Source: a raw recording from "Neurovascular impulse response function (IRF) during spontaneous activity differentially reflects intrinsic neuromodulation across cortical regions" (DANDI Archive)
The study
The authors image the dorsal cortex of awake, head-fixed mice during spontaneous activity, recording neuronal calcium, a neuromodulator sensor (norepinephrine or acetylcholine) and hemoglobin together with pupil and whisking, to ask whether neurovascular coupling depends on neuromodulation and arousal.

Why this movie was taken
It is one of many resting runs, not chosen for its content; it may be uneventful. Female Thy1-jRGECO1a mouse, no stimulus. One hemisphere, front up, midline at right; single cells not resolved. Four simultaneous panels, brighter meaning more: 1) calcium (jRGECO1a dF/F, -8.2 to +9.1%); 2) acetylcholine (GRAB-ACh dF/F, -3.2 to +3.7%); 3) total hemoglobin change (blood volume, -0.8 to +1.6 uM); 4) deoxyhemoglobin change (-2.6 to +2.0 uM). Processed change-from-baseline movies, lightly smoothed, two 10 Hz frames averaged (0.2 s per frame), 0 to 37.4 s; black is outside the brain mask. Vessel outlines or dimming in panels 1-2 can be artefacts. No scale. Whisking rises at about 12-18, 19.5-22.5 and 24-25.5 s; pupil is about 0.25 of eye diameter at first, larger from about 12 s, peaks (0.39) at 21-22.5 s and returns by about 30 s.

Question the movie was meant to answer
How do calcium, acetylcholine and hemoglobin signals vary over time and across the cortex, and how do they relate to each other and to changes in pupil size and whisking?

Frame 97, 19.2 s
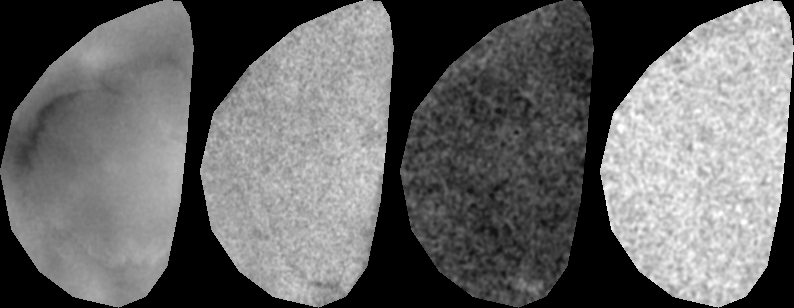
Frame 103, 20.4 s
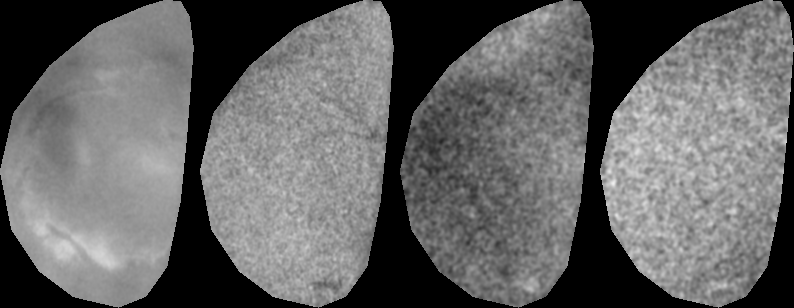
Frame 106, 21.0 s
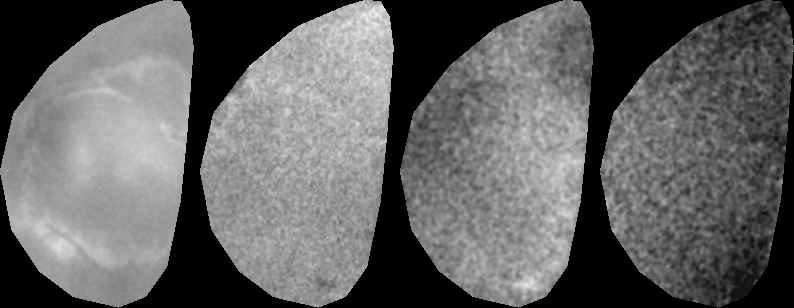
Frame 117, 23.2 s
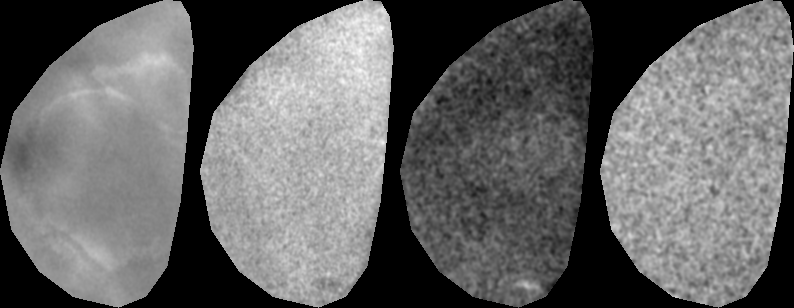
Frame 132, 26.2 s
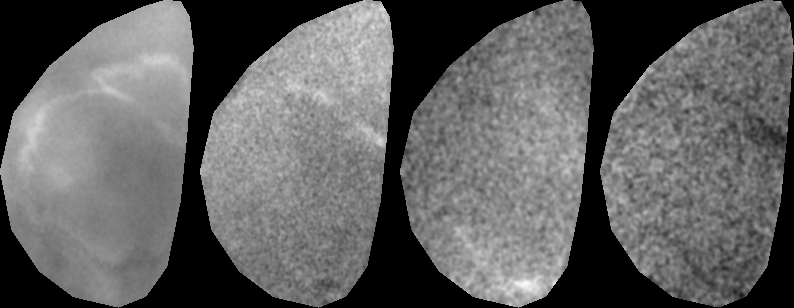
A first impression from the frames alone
Near-uniform deoxyhemoglobin cycle every 3-5 s that starts with arousal and continues at rest. Frames: deoxyhemoglobin is high at 19.2 s, at its floor near 21.2 s, high at 24.4 s, low at 26.2 s, very high at 28.8 s, low by 30.8 s and high again at 32-33 s. Each swing is almost uniform, while calcium over the same seconds is patchy and differs from cycle to cycle. Swings continue after whisking ends (25.5 s) and after the pupil has returned (about 30 s). Before arousal (6.4-11.6 s) deoxyhemoglobin stays high with small swings. Inference: arousal may kick a poorly damped vascular or systemic oscillator that then rings on its own. Known vasomotion is usually slower and more regional, so a blood-pressure, heart-rate or breathing rhythm is a serious rival.

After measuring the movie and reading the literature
Brain oxygen swings mostly follow whisking bursts
In one resting mouse, oxygen-poor blood across one brain hemisphere rose and fell every four to five seconds; the largest swings are predicted by bursts of whisking, two small later ones are unexplained, and five other recordings gave no clear sign of a rhythm that runs by itself.

What could not be tested comes first. Respiration, blood pressure and heart rate were not recorded in the clip, and the full run, other hemisphere and non-brain reflectance were not available. The late part of the cycle (27-37 s) is not explained by whisking (r = 0.05) or calcium (r = 0.14).

The cycle itself is real in this one clip. Deoxyhemoglobin peaks at 19.4, 24.2, 29.0, 32.6 and 35.8 s, about 0.23 Hz, and its swings shrink from 2.8 to 0.5 uM. It is synchronous across the hemisphere, but larger near the midline and in vessels, and total hemoglobin leads it by half a second. These features point to blood rather than a lamp. Averaging to 0.2 s cannot make a 4 s rhythm; a 37 s excerpt can make chance swings look regular.

The claim that arousal starts a self-running oscillator is not supported. A whisking kernel learned from other movies predicts deoxyhemoglobin beyond every circular shift in 4 of 5 movies, with r = 0.83 in this one. It is about 3 s long and does not oscillate. Three whisking bouts match the large troughs, so the period of the big swings may simply be the spacing of the bouts. A second trough 3-6 s after a large one occurs in 12 of 20 events across six movies, the base rate (0.59), and 2 of the 12 are the cycles in question. The power peak is significant in 0 of 5 other movies.

Several results go the other way. Counting troughs after whisking gives 5 of 7 here against 59% by chance, which shows nothing. The trough at 2.0 s came without whisking. One of five movies has larger swings in quiet periods (all). Autocorrelation peaks at 3-5 s pass p < 0.05, uncorrected, for total hemoglobin in 3 of 6 movies and for deoxyhemoglobin in 1 of 6. Calcium correlates only weakly with deoxyhemoglobin here, so movement may act partly through breathing or neuromodulators rather than calcium-visible activity. That mechanism is untested.

Movement-driven, brain-wide hemodynamic swings are known (PMC8802326), as are global oxygen changes with breathing (PMC6893036). The source paper was not found; its abstract does not mention this rhythm. What remains new is at most two small cycles in one clip. Full runs with respiration and finer whisking traces would settle it.

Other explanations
1) Poorly damped vascular/systemic oscillator kicked by arousal (first reader). For: intervals stay near 4-5 s while amplitude decays; the late two cycles (0.5-1.1 uM) have no whisking or calcium explanation (r = 0.05, 0.14); HbT autocorrelation peaks at 3-5 s in 3 of 6 movies including this one. Against: a second trough 3-6 s after a large trough occurs in 12 of 20 events in six movies, equal to the base rate of 0.59, and 2 of those 12 are the cycles in question; the aligned mean of the 20 shows one overshoot and no further cycle (averaging would blur a variable period); the clip's largest HbT rise (1.07 uM, 1.4 s) is followed by no comparable ringing; HbR power peak in 0 of 5 other movies. About 8%.
2) Breathing or pressure changing along with movement. For: global, midline/vein-weighted, HbR swing (0.7-2.8 uM) larger than HbT (0.03-0.76 uM); breathing changes cortical oxygen in head-fixed mice. Against, softly: HbT moves too and leads by 0.5 s. Not testable here. About 12% as sole cause; plausible contributor and a candidate for the late cycles.
3) Transient vasomotion burst. For: 0.23 Hz lies in the 0.05-0.25 Hz band of bursts in awake mouse. Against: reported as patchy, and in flow weakest in veins; this is synchronous (HbR is naturally venous, so the vein point is soft). About 5%.
4) Artefact (LED drift, motion, cardiac aliasing, averaging). Against: vessel-structured maps and HbT-HbR lag. Cardiac aliasing at 10 Hz sampling cannot be formally excluded, but would need a heart rate steady to a few hundredths of a hertz through arousal, and should favour HbT over HbR (inference). About 3%.

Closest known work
Nearest: PMC8802326 (opened in part). Whisking and fidgeting drive much of spontaneous hemodynamics, and signals called vasomotion turned out largely movement-driven. Same: the large swings. Left as new: at most two small late cycles in one clip.
PMC6893036 (opened in part): cortex-wide oxygenation with locomotion, partly breathing. Differs: locomotion.
PMC4922613 (opened in part): global blood-volume component correlated with pupil. Differs: visual stimuli, no HbR.
PMC10592480 (opened in part): same mouse line; movement gives HbT up, HbR down. Differs: locomotion, connectivity focus.
PMC12361817 (opened in part): transient 0.05-0.25 Hz bursts in awake mice. Differs: patchy, arterial-wall.
PMC11177117 (opened in part): instrument and example traces.
PMC11023696 (abstract only): global vasomotion locked to a 0.25 Hz visual stimulus; externally paced.

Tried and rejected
Illumination artefact: disfavoured by vessel-structured maps and 0.5 s lag; not directly checked, because non-brain pixels are masked. Repeating HbR oscillator: 0 of 5 other movies in power, mixed in autocorrelation. Ringing after large troughs: 12 of 20, at base rate; aligned mean shows one overshoot. Calcium-only account: fails at 27-37 s. Whisking-only account of the late part: fails, r = 0.05. Trough-by-trough matching to whisking: uninformative. Pupil as driver: r = -0.51, weaker than whisking. Limits: whisking is known only in 1.5 s bins; 37 s holds about eight cycles; AR(1) is a simple null; clips were mostly drawn from the half of each run with most pupil change, which favours movement-linked swings. Frame averaging to 0.2 s and smoothing of 1.5 px cannot create a 4 s rhythm, though a short excerpt can make chance fluctuations look periodic.

